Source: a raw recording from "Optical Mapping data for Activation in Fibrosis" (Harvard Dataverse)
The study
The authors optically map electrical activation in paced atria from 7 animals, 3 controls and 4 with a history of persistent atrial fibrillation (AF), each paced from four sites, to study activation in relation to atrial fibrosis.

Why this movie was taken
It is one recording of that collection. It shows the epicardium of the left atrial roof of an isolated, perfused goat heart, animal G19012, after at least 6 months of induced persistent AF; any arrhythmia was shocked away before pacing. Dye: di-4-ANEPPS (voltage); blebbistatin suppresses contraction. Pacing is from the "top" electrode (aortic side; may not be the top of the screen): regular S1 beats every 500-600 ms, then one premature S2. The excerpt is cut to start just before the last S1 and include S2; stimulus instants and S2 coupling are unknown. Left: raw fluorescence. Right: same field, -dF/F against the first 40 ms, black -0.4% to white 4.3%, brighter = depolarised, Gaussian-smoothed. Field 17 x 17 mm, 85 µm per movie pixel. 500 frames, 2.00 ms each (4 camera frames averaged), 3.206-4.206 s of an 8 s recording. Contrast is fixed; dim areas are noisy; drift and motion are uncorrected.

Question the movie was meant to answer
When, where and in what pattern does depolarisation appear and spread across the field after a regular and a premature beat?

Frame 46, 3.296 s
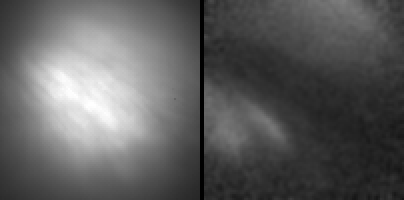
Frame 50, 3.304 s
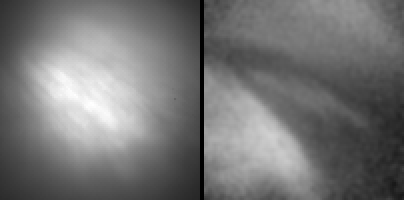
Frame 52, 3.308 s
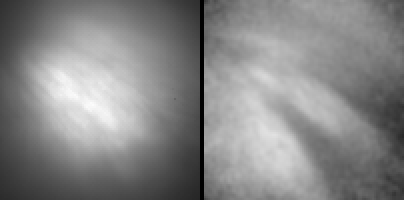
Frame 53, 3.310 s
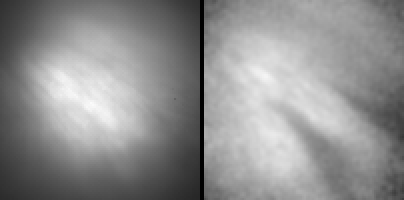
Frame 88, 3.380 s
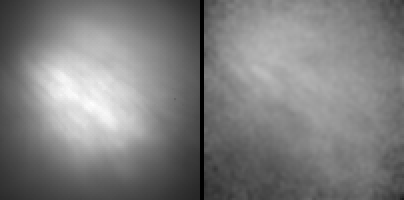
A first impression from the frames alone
Early-firing muscle depolarises in two steps, the second together with the middle bundle. Frames show a faint, borderless rise from about 3.282 s. The notes traced a second, steeper step near 3.308 s as the middle bundle fires, and S2 shows the same early diffuse rise. A single coupled layer would usually show one rapid upstroke, because sodium channels activate within a few milliseconds. The voltage dye blends signal from different depths, so two layers firing roughly 10-20 ms apart could give this shape. Inference: deep muscle fires first and the surface layer follows when the bundle fires, which would make this a surface view of transmural dissociation. A long electrotonic foot or lateral light scatter could also contribute.

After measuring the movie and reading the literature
A slow, kinked upstroke of unproven depth
In the upper part of this goat left atrium the surface brightens slowly with a kink on both paced beats, as if each pixel mixed light from muscle firing at two times about 15 ms apart, but the movie cannot show whether the early muscle is deep or merely nearby.

The test that would decide this finding, recording at two optical depths or from both surfaces, cannot be run on these movies. Whether the early muscle is deep stays open.

What is seen is narrower. In the upper part of this left atrial roof the muscle depolarises over about 27 ms, where the lower-left muscle takes about 14 ms. The rise starts at frame 38-39, ramps, then steepens at about frame 51 when the middle bundle fires. It recurs in 2 of 2 beats. In the unsmoothed panel two steps fit better than one at 57 of 70 sites in the first beat and 61 of 70 in the second, so smoothing did not make it. Yet only 1% and 2.5% of about 2,490 pixels show two separate slope peaks, so "two steps" overstates a ramp with a knee.

The best evidence that two populations share pixels is the trade-off between components. Moving 7 mm from the bundle, the late step shrinks from 2.90 to 1.06% and the early one grows from 0.87 to 1.76%, while the late step shifts by only about 2.4 ms in the first beat. I infer mixing, at about 0.6.

Two arguments I first used do not hold. The early rise looks almost simultaneous over 9 mm, but with an equally early window travelling fronts in three other movies also look nearly lag-free, because blur sends light ahead of the front. And a three-component description fits controls better than this movie. Slow surface conduction with a blurred foot therefore remains a serious rival, at about 0.2. The early source spreads more widely than light around the lower-left muscle, and glare from outside the field with that blur is too short-ranged, but a broad surface source or a wider veil is not excluded.

In the first beat, balanced two-step shapes fill 48% of 350 sampled pixels here, 23-36% in three other AF movies, and 1% and 13% in two controls. One control has some, and the second beat of one AF animal is as fast as a control. This gives no claim about AF.

The matched paper gives one activation time per pixel and does not discuss upstroke shape. The nearest opened work, in rabbit ventricle, already separates depth and lateral contributions to the optical upstroke. What remains new is a single goat atrium in which the kink is about 15 ms wide on both beats. If mixing is the cause, activation times near this edge partly reflect it; that is inference.

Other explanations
1. Slow surface conduction from the top, with an optically blurred foot, then a second front along the bundle (about 0.2). For: a check shows that a travelling front plus blur gives a nearly lag-free foot early on; 0.25% onset moves from f40 to f43 over 6.4 mm; t50 maps show gradients. Against: second-step time nearly constant over 7 mm.

2. Glare from tissue outside the field (about 0.1). Against: with the blur measured at the lower left it predicts 0.16 at 3.7 mm, measured 1.00. A much broader veil is not excluded; early counts are flat over 0.3-3.7 mm, which a veil could also give.

3. Electrotonic foot (about 0.05). The first step reaches 40-60% of height over several mm; the atrial space constant is about 1 mm (established knowledge).

4. Averaging, smoothing, fixed contrast, excerpting or drift (under 0.05). Four-frame averaging spans 2 ms and the Gaussian 1.4 ms, against a 15 ms separation; the raw panel shows it; controls through the same processing have 11.7-11.8 ms median rises. Spatial averaging of a moving front inside a 5x5 box (0.85 mm) cannot by itself supply 15 ms unless conduction is below about 0.06 m/s (inference). Optical projection through depth, by contrast, could produce the shape and is the explanation itself.

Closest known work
Nearest opened: PMC4400155 (passages), rabbit ventricle; splits the optical upstroke into depth-weighted and lateral-scattering parts using transmural microelectrodes. Same: a slow optical upstroke reflects depth and lateral mixing. Differs: ventricle, near-infrared dye, depth measured directly. Left as new: only that goat left atrial roof shows a kinked upstroke with about 15 ms between components, at S1 and S2.

PMC9901579 (passages): sheep ventricle; allows up to two activation times per upstroke, requires a 75% valley between slope peaks, and says upstroke shape depends on the order in which layers fire. Nearly all pixels here fail even my laxer two-peak test.

PMC6798176 (passages): mouse ventricle; slow conduction and scatter slow the optical upstroke. Fits rival 1 too.

PMC7047215 (passages): model and human data on endo-epicardial dissociation; cites goat persistent AF with fibrosis in the outer 1 mm. Plausibility only.

PMC8496790 (opened): same preparation, not this feature.

PMC4668124 and PMC4568403 (simultaneous endo/epi optical mapping, sheep and human), cited in PMC7047215: tried, not in the collection. PMC13098657: abstract opening only.

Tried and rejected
Strict two-peak count: 1-2.5% pass. BIC gain alone: also met in 71% and 94% of sampled control pixels, so height balance and separation were added.

Withdrawn after rechecking: (a) early synchrony as evidence against propagation. My earlier positive controls used longer windows; with an early window, travelling fronts in three other movies also appear nearly lag-free. Injected lags were recovered in median, but at 0.3 amplitude the 5-95% range was wide (-2 to 2 ms for 0; 2.2 to 11 ms for 6). (b) The 99.4% three-component fit: controls score higher.

A check itself had poor points: in G19012's lower-left front 11.0 ms with amplitude 3.37, and the farthest G19003 and G19004 sites at amplitude 0.47 and 0.44.

Out-of-field light with the measured blur fails to give the extent. That blur estimate includes motion of the lower-left front, so it is an upper bound near its edge.

